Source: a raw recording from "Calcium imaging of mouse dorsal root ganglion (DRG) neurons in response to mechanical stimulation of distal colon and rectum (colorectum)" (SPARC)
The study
The colorectum, spinal nerves and T12 to S1 DRGs were kept together ex vivo in warm Krebs solution. The colorectum was stimulated mechanically (distension, mucosal shear) and then chemically, to characterise the chemosensitivity of its afferents and locate their cell bodies.

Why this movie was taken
It is one of many recordings, by ganglion and stimulus. Here: T13 ganglion, mouse 20200923, saline group; the file name indicates graded distension (steps from 15 to 60 mmHg). VGLUT2 sensory neurons express the calcium sensor GCaMP6f (brighter when calcium rises); widefield. Left: fluorescence as deposited, reduced in size. Right: same field, aligned, each spot's rise over its baseline relative to its surroundings (black none, white 5%), lightly smoothed; it hides field-wide changes, and movement, focus shifts or debris can light it up. Rings or crescents during shifts are probably dust. One frame in 7 of 1225 was kept (175), so brief events can be missed. No time stamps, onset times or scale; complete recordings of this series last about 30 to 35 s. Only a small share of a ganglion's neurons serve the colon. Not chosen for its content; it may be uneventful.

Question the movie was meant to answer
Do any neurons in this ganglion change their calcium signal during colorectal distension, and if so, which and when?

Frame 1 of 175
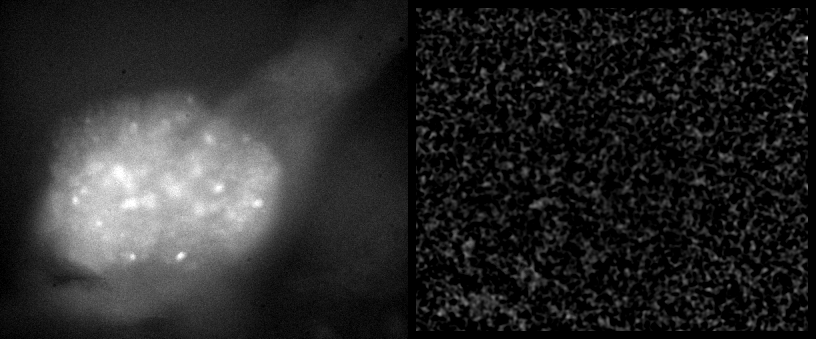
The T13 ganglion houses the cell bodies of sensory neurons whose axons split, one branch running to peripheral tissue and the other to the spinal cord. A small minority of them innervate the colorectum, through the lumbar splanchnic nerve. When distension stretches the gut wall, mechanically gated channels in those endings depolarise them. If threshold is reached, spikes travel up the nerve and can invade the soma, where voltage-gated channels admit calcium and GCaMP6f brightens. Graded pressure can separate low-threshold afferents from those recruited only near noxious levels. In other work, low-threshold muscular afferents are rare in the splanchnic path and adapt faster than pelvic ones, while its common mesenteric afferents have high thresholds and often adapt rapidly [PMC6288476]. A responding soma here might therefore rise late and only briefly, rather than stay up.

At this moment the ganglion appears to be at rest. Its packed VGLUT2 neurons glow as an oval mass that tapers into a dimmer nerve or root, and a few somata stand out. Their brightness alone does not mean firing: it could reflect more sensor, higher resting calcium, a shallow position or poor health. The change map shows only fine noise and a few faint, irregular patches near the ganglion's lower margin, none convincingly soma-shaped, so no neuron can yet be called active. Whether distension has begun is unknown.

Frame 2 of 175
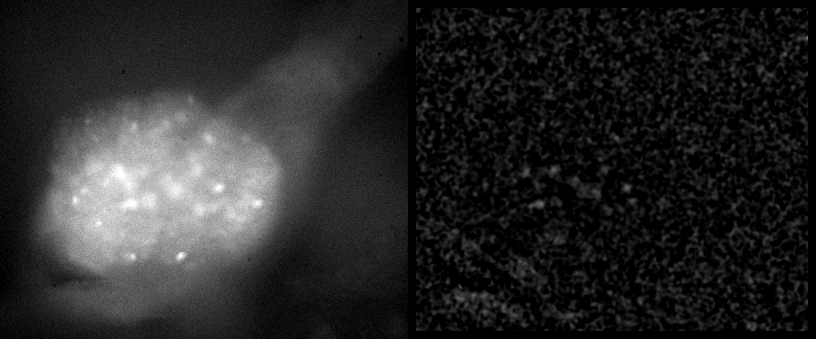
The ganglion still shows no clear sensory response, but several somata near its centre now sit slightly above baseline. About five faint, roughly soma-sized spots stand out in the change map, and most coincide with neurons that were already bright at rest. Each rises only a percent or two, and the fluorescence view looks essentially unchanged.

If this is calcium, a few neurons may have fired a spike or two; the interval is probably about 0.2 s, long enough for GCaMP6f to begin rising. However, so many already bright cells rising together, when few neurons here should serve the colon, fits a slight focus shift or movement at least as well. A true afferent response should grow or persist in particular somata while their equally bright neighbours stay flat.

The diffuse patch below the ganglion persists without taking the shape of a cell, so it remains unlikely to be neuronal firing.

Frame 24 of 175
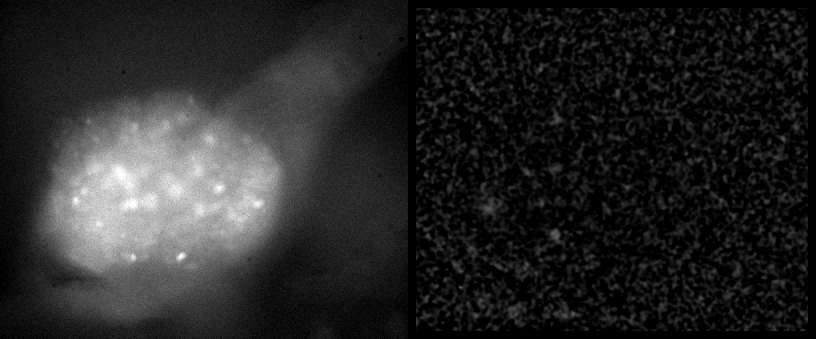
Two places in the ganglion now behave more like single neurons than anything earlier, and the one at the outer end, away from the nerve, is the more convincing. Its soma-sized patch rises abruptly over frames 10 to 12, climbs to nearly 3% over its surroundings by frames 18 to 21 and has lost about a quarter of that by frame 24. If it is calcium, this neuron probably fired several spikes. In other work on colorectal afferents, one spike usually gives more than 3% in a focused soma, clears within 1 to 2 s, and sums with the next above about 0.5 spikes per second [PMC6513768]. So small a signal over about 2 s fits a soma blurred below focus.

A second spot, nearer the lower margin, is a faint smudge from the start and levels off near 2% from about frame 15. That flat course, with no separate peaks, looks less like spiking.

The whole ganglion steps by about a twentieth of a soma's width at frames 8 to 9. Most of the early central group has faded without growing, which favours movement there. The lower-margin spot also rises close to that step, so movement may explain it too. The outer-end rise begins later and has no matching step. Without pressure timing, neither can be tied to distension.

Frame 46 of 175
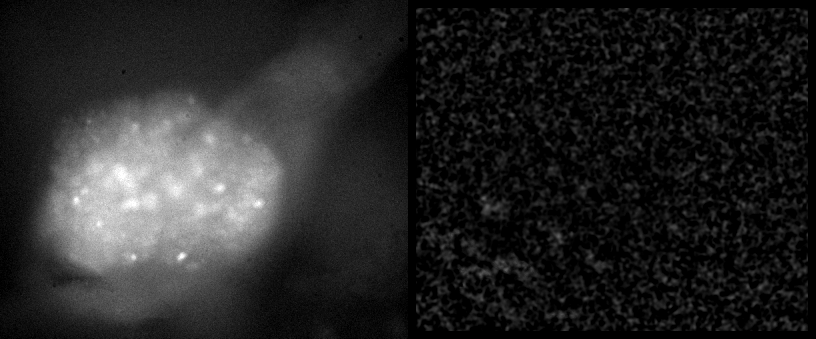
The outer-end neuron has now given two further rises, which makes it the better candidate for firing. Its signal recovers to about 2.4% at frame 26, sinks to near zero by frame 39, then climbs again from about frame 42 to 1.6% at frame 45. Separate rises at one place, each followed by a decline over a second or more, suit bursts of spikes. In other work GCaMP6f in these somata usually returns to baseline within 1 to 2 s [PMC6513768], so the slow fall after frame 26 suggests a few late spikes slowed it.

The spot nearer the lower margin stays up near 2%, is clearest around frame 39 and drops by half at frame 45. If this is calcium, the cell kept firing at a low rate for several seconds, as a slowly adapting stretch afferent could; spontaneous firing would look similar. A steady focus offset would also give such a plateau.

Meanwhile, irregular streaks strengthen along the ganglion's lower edge around frame 39, just as the ganglion begins a slow sideways drift of a few hundredths of a soma's width. They follow the tissue border, not somata, so they are movement. The outer-end rise near frame 45 falls within this drift, so movement is not excluded, and neither signal is a confirmed distension response.

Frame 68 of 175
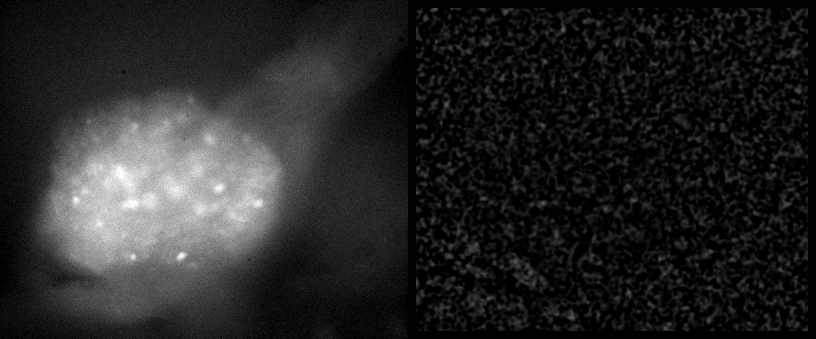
Both candidate neurons decline over these roughly 4 s. The outer-end neuron's latest rise halves by frame 48 and is close to baseline by about frame 55. A rise of a second or less followed by a fall over 1 to 2 s is what a short burst should look like with GCaMP6f, so its brevity does not count against it.

The neuron near the lower margin peaks again at about 2% around frame 50, no higher than at frame 39, then falls to about 0.6% by frame 60. It does not go fully silent: a faint spot stays at the same place through frame 68. Its dip near frame 45 and new peak could be intermittent bursts on a raised baseline, either spontaneous or in response to brief changes in gut tension. The lingering residue is harder to explain by spikes, since calcium should have cleared within a second or two, and suits a small focus offset better.

The streaks along the ganglion's edge neither rise nor fall with either cell, which argues against a shared jerk but not against slow tilt. No other soma is clearly recruited, and there is still no sustained distension response.

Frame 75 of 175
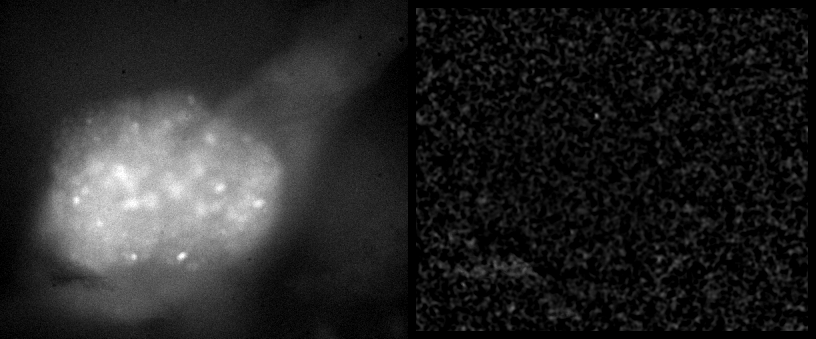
The ganglion shifts on its bed, and no neuron shows a convincing calcium rise over this roughly 1.3 s interval. Between frames 72 and 74 the whole cell mass steps toward the nerve by about a twentieth of a soma's width, and the tissue beneath it moves further. A few soma-sized flickers in the central group around frames 69 to 71 end at this step, so they do not count as recruitment. The last trace at the lower-margin neuron, about 0.6%, also vanishes with it. Calcium clearance would not wait for a movement, so part of that cell's weak signal was probably position or focus.

The same step gathers scattered patches along the lower border into a continuous band by frames 73 to 75. A band that spans many cell widths and follows the border is unlikely to be firing. Pinpoints that appear at frames 74 and 75 are far smaller than a soma and fit fixed dust passing relative to moving tissue.

Gut distension could tug the ganglion through its nerve, but so could spontaneous colonic contraction or bath flow, so this movement does not mark stimulus onset.

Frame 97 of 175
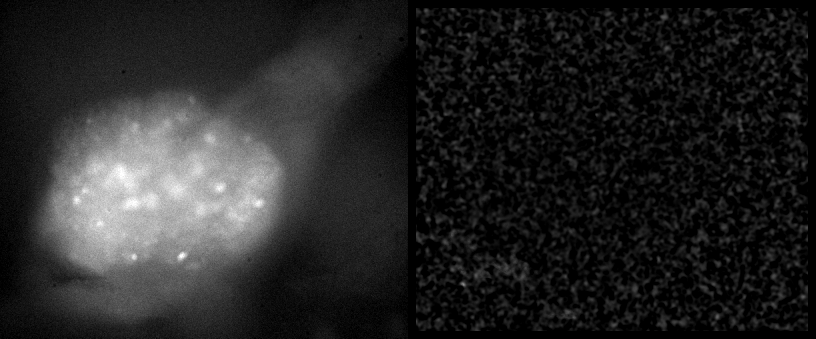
A neuron in the middle of the ganglion gives a brief rise, the first there that does not come with movement. It grows from about frame 90, reaches roughly 1.5% over frames 92 to 96, about 1 s, and is nearly gone by frame 97, while the ganglion holds its position. The patch is soma-sized, bright at its centre and without a paired loss. In another recording of this ganglion at a different focus, a neuron at this exact place brightens by about a tenth during distension. This is therefore probably the same cell, blurred out of focus, firing one or a few spikes.

Everything else stays quiet. Both earlier candidates, at the outer end and near the lower margin, remain within the noise or close to it, and no sustained response is under way. That is not surprising for T13, whose splanchnic afferents are often high-threshold or rapidly adapting [PMC6288476]. Pressure may be low, or the responding cells too few or too deep.

The band along the lower border strengthens and weakens and spreads briefly toward the outer end around frames 79 to 82. The ganglion keeps the position it took at frame 74 throughout, so this flicker is not further sliding of the cell mass.

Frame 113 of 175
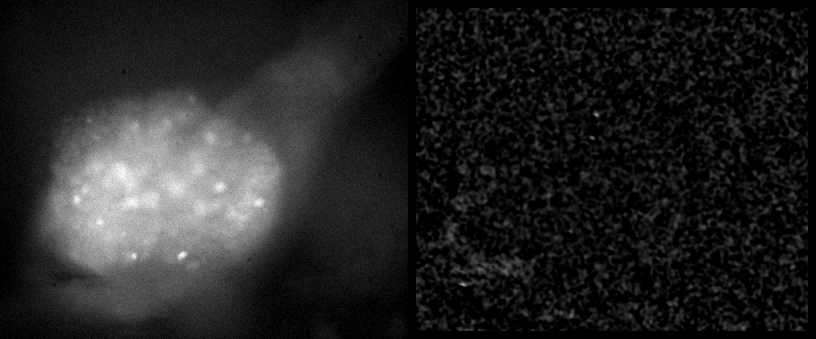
The ganglion slides back and then shifts again over these roughly 3 s, and its neurons show no new convincing response. It eases toward its earlier position over frames 98 to 104, when the lower-border band is faint, then steps away at frames 105 to 106 by a little under a tenth of a soma's width, when the band rebuilds. A pinpoint beside the dark cleft under the ganglion is lost and regained on the same schedule. Two others, near the upper margin toward the nerve, strengthen after the step, as fixed dust would when the tissue moves behind it. This match makes ganglion movement the likely cause of the band, whether gut tension or bath flow drives it.

A different change starts at frame 111 and is large by frame 113: the whole field dims. The cell-free bath loses a tenth or more of its light, the bright ganglion only about 2%. Neurons falling silent could not darken empty bath, so this is a loss of stray or background light, perhaps from a change at the bath surface or a shadow over the preparation.

At frame 113, one or two soft patches near the outer end approach soma size. They arrive with the band, so only persistence after it fades would suggest firing.

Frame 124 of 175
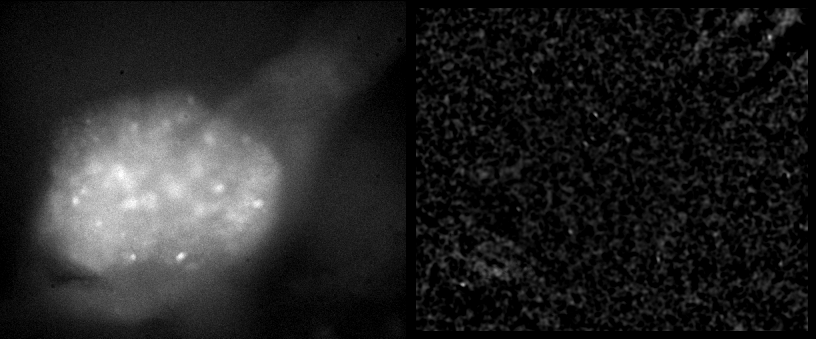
The ganglion is disturbed mechanically again, and no neuron shows a convincing calcium response over these roughly 2 s. At frames 116 to 117 the cell mass jumps back by about a tenth of a soma's width, then jitters until frame 124. Pinpoints multiply from frame 118, as expected if fixed dust now lies over different tissue. The soft patches at the outer end fail the persistence test: they change outline from frame to frame and have largely dispersed by frame 124. The band along the lower border stays until about frame 122, then becomes a broader patch, still wider than a soma and without a clear outline.

At frame 124 the far part of the nerve starts to shift sideways, toward the ganglion's lower side, and streaks appear there next to a strip with no rise. Axons can carry GCaMP6f, but such paired gain and loss along an edge fits displacement better than spikes.

The field-wide dimming that began around frame 111 persists throughout, equally in tissue and empty bath. Together with the restless ganglion, it suggests something is disturbing the bath or light path. Distension of the gut need not be involved, though a pull through the nerve is not excluded.

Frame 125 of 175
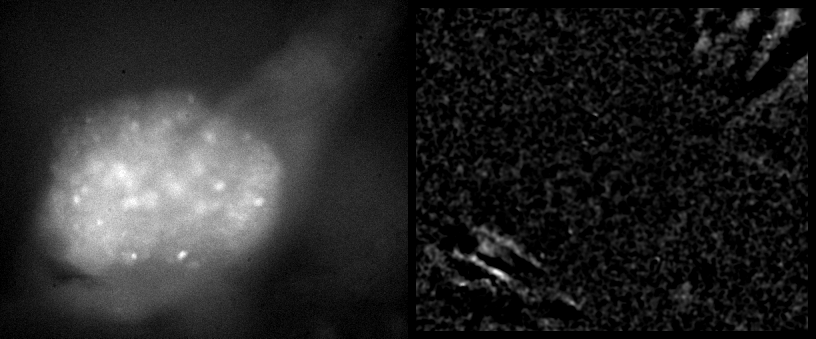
The nerve swings sideways and jolts the ganglion: a fast mechanical event, not a wave of firing. In one step, probably about 0.2 s, the far part of the nerve moves across its own axis by about a soma's width. The nerve close to the ganglion moves far less, and the cell mass only about a tenth of a soma. Movement that shrinks toward the ganglion shows that the disturbance enters from the nerve side. Its sideways direction does not resemble a simple pull along the nerve, although sliding along a straight bundle is hard to see.

At the lower border near the outer end, the tissue along the cleft shifts relative to the somata, leaving sharp parallel ridges of apparent gain separated by strips of loss. Calcium entry would brighten whole somata or axons instead. The central somata keep their spacing and show no matching rise.

In the same step the field-wide dimming ends, and light returns to tissue and empty bath alike. A contraction of the colon would not light up the bath, so something acting on the bath, the light path or the preparation is the likelier common cause, though their coincidence does not prove it. Weak responses beneath these edges would now be masked.

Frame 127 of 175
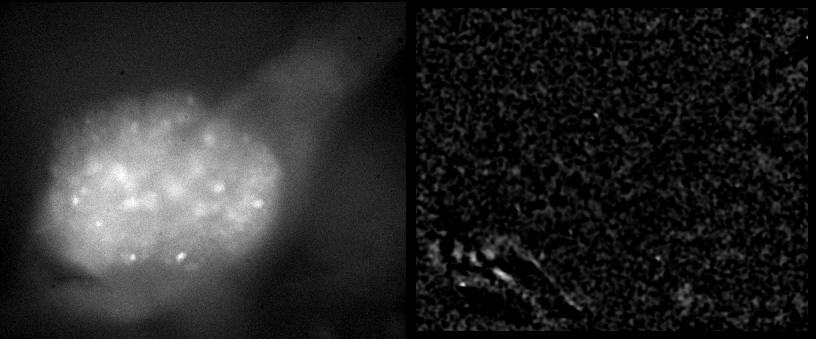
The nerve springs back at once, and the ganglion's lower border recovers only partly. The far nerve is almost back in place by frame 126, one step after its swing. The streaks still seen there at frame 126 are mostly carry-over from the map's smoothing in time, and they are gone by frame 127. Calcium clearance could dim firing axons, but it would not also restore the neighbouring strip of loss, so this recovery in about 0.2 s supports elastic recoil after a brief knock. It does not show what knocked it.

At the border, the displacement holds through frame 126, then falls by rather more than half at frame 127. The long ridge breaks up, leaving a short bright remnant and a row of patches near the outer end. Some of these approach soma size, but they appear together, with strips of loss between them, as the ridge breaks. They are probably tissue settling into a new position, not several neurons recruited at once. The interior somata remain quiet, so no delayed afferent response has followed yet.

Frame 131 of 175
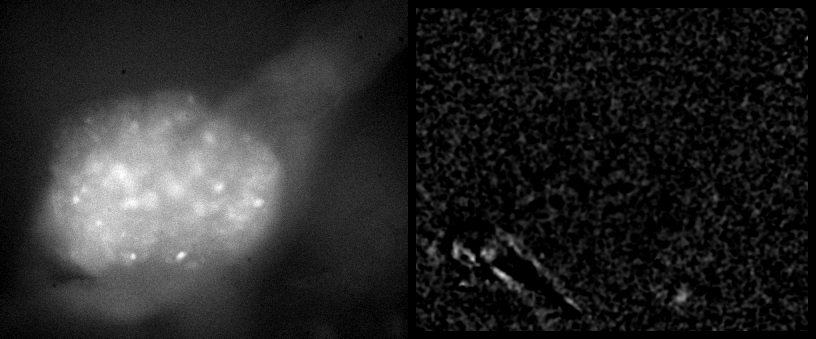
The ganglion's lower border is not settling steadily: it slips and recovers repeatedly as the ganglion is jolted a second time. Over roughly 0.7 s the border's displacement grows again at frame 129, falls at frame 130 and is rising at frame 131. At frame 130 the whole cell mass jerks by about as much as in the first jolt, this time without a large swing of the nerve. A loose or unevenly attached border, shaken from outside, would behave like this; one steady pull would not. Gut contraction, bath movement and slippage all remain possible.

The two ridges keep their general places and sharpen slightly, with a widening strip of loss between them. Near the outer end, the row of patches reorganises into a curved rim around a dark centre, beside one compact, soma-sized patch. The rim suits a shifted edge or dust better than a cell filling with calcium. The compact patch has persisted since frame 127, so it could be a neuron, but it sits against the loss and would need to outlast the ridges to count.

The patch below the ganglion grows more compact, yet lies outside the cell mass, so it is probably not a soma here. The interior neurons remain silent.

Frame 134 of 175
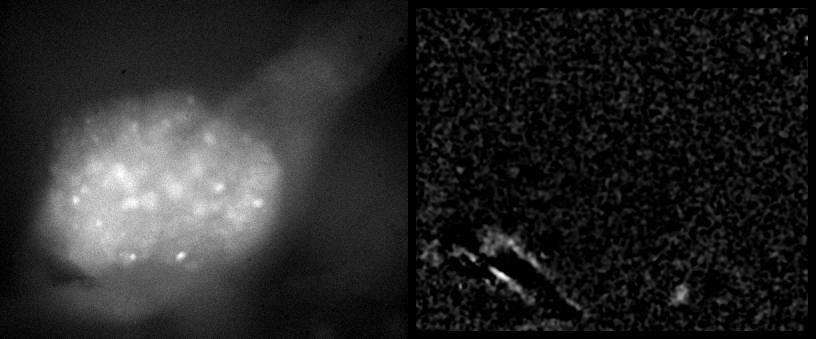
The ganglion's lower border is still creeping under strain, and the one possible neuron there has failed its test. Over roughly 0.5 s the compact patch near the outer end loses its own outline, spreads, and by frame 133 joins the inner ridge as a broad arch. Calcium in a soma should stay within that cell's outline as it rises or clears, so a signal that merges into a neighbouring edge is better explained by tissue sliding or tilting.

The curved rim shrinks to a thin streak over the same frames, while the outer ridge brightens and the loss between the ridges persists. This gradual reshaping after the fast jolt suggests slow viscoelastic settling, or a pull that is still acting. The nerve stays quiet, which gives no sign of a renewed tug along it.

In the interior, one small spot toward the outer end appears only at frame 134, too briefly to count. No afferent is convincingly recruited.

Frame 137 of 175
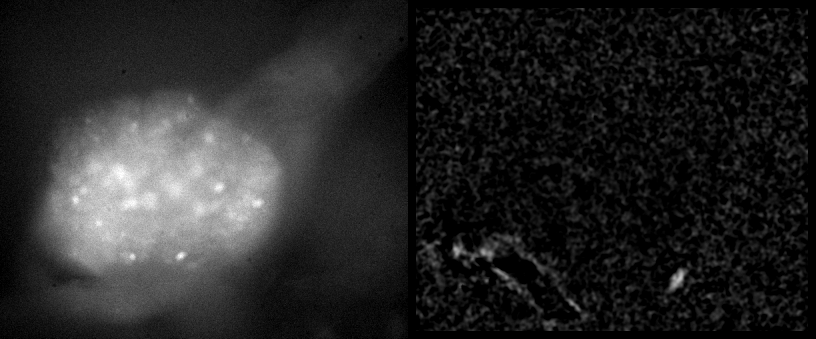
The ganglion's lower border is pulled to its furthest point and then recoils, almost as fast as the nerve did. Its displacement peaks at frame 135, when the far nerve also flicks slightly, and about three quarters of it is gone by frame 137, roughly 0.4 s later. The outer ridge thins and dims, the inner arch loses strength and the strip of loss between them narrows. Gain and loss shrinking together suggest elastic tissue springing back, so the border has neither settled permanently nor merely crept. A small nerve movement at the peak again links the two, but what moved them is not shown.

Two small patches gather near the outer end at frames 136 and 137. They sit where the arch is breaking up, so they are probably reshaped edge unless they outlast it.

The patch outside the cell mass brightens and, between frames 135 and 136, jumps toward the ganglion by about a soma's width. A firing soma would brighten in place, so this is better explained by moving tissue or debris. The interior spot from frame 134 has faded without growing, and no afferent is convincingly recruited.

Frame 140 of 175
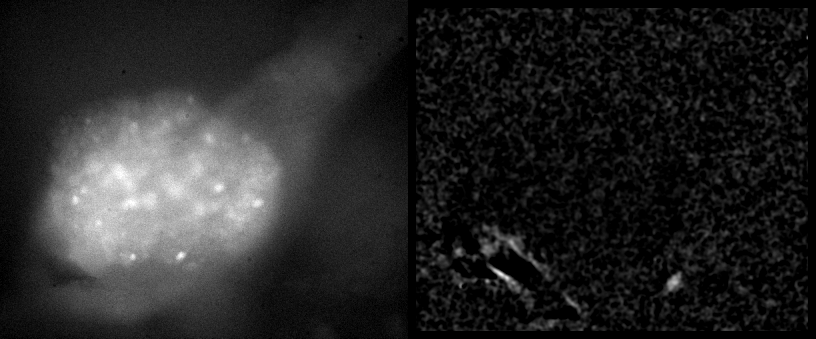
The ganglion's lower border is being strained again, so the recoil at frame 137 was only a brief partial release. Over roughly 0.5 s the displacement roughly doubles, the outer ridge strengthens in every frame, the inner arch sharpens into a line facing it, and the strip of loss between them stays deep. Gain and loss persisting side by side along the cleft again point to tissue sliding or tilting, not calcium entry. The nerve shows no streaks, so this pull need not come through it; uneven slippage on the bed, bath flow or slow gut movement could each do this.

The two patches near the outer end fail their test: one dims and the other blurs into the arch, whereas a firing soma would keep its outline. The patch outside the cell mass keeps most of its size and strength, so it is not simply passing through. The interior neurons remain silent, so renewed strain at the border brings no detectable afferent firing with it.

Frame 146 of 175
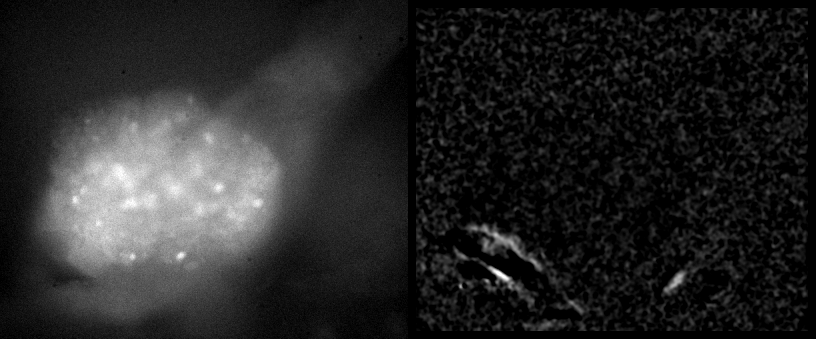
The ganglion's lower border is still being displaced, now over a longer stretch of edge, and no neuron fires detectably alongside it. Over roughly 1 s the inner arch gathers into a continuous rim that lengthens toward the outer end. The outer ridge stays strong, apart from a slight dip around frame 143, and the loss between them persists. A small patch at the outer end draws out into a streak in line with this ridge, as a sliding edge would and a calcium-filled soma would not. The displacement lurches at frame 141, slips back a little, and then climbs to about a sixth of a soma's width by frame 146. This more sustained course, unlike the jolt at frame 125, suggests creep under a lasting load or settling on the bed.

The patch outside the cell mass stays near the same place, elongates and gains a zone of loss beside it by frame 146, so shifting attached tissue is likelier than free debris. The nerve and interior somata stay quiet, so if distension is being held, it recruits no visible afferent here.

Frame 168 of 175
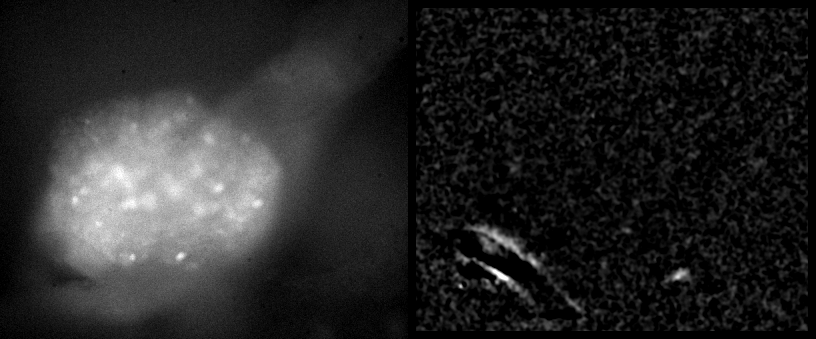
A neuron in the middle of the ganglion brightens briefly again, while the lower border holds a steady displacement for about 4 s. At the place that rose around frames 92 to 96, a soma-sized spot appears at frame 162, peaks near 2% at frame 163 and is back near noise by about frame 167. The ganglion hardly moves then, and the spot has no paired loss. Two similar transients at one place, the place of a distension-responsive neuron in another recording of this ganglion, are best explained by that cell firing a few spikes out of focus. It does not stay active, as a slowly adapting afferent would.

Two fainter spots behave differently. One near the lower margin on the nerve side steps up at about frame 150, and another near the upper outer part creeps up to about 1.5%; both then persist. Low-rate firing could do this, but a slow rise without separate peaks suits focus drift at least as well.

The border's inner rim, outer ridge and loss keep their places. Such a plateau suggests that tension has balanced elastic resistance, or that the ganglion has settled. A held distension could maintain it, but a slipped ganglion would look the same. The patch outside the cell mass shortens and drifts slowly, as loose tissue or debris would.

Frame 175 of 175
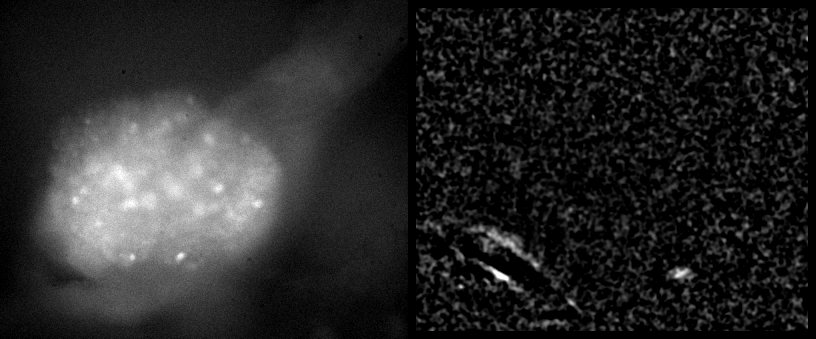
The ganglion ends the recording without a sustained distension response, and no new neuron is recruited in this last second or so. The mid-ganglion neuron stays near baseline after its brief rise around frame 163. The two faint spots, near the lower margin on the nerve side and in the upper outer part, remain raised by about 1.5%, as they have since about frames 150 and 155. A low spike rate could sustain so small a calcium rise, as could slight tilt or focus drift, and neither spot shows the separate peaks that would favour spikes. Noise rises across the whole field in frame 175, so the last frame adds little.

The border stays displaced by the same amount to the end. Its more broken look in frame 175 is noise, so no release of gut tension can be inferred.

Overall, the mid-ganglion neuron, with brief rises near frames 93 and 163, is the best-supported active cell. The outer-end neuron's stronger rises, over frames 11 to 30 and near frame 45, come next. The lower-margin signal is weaker because it partly follows movement. Without pressure timing, none can be assigned to distension, and weak, deep or brief responses could have been missed.

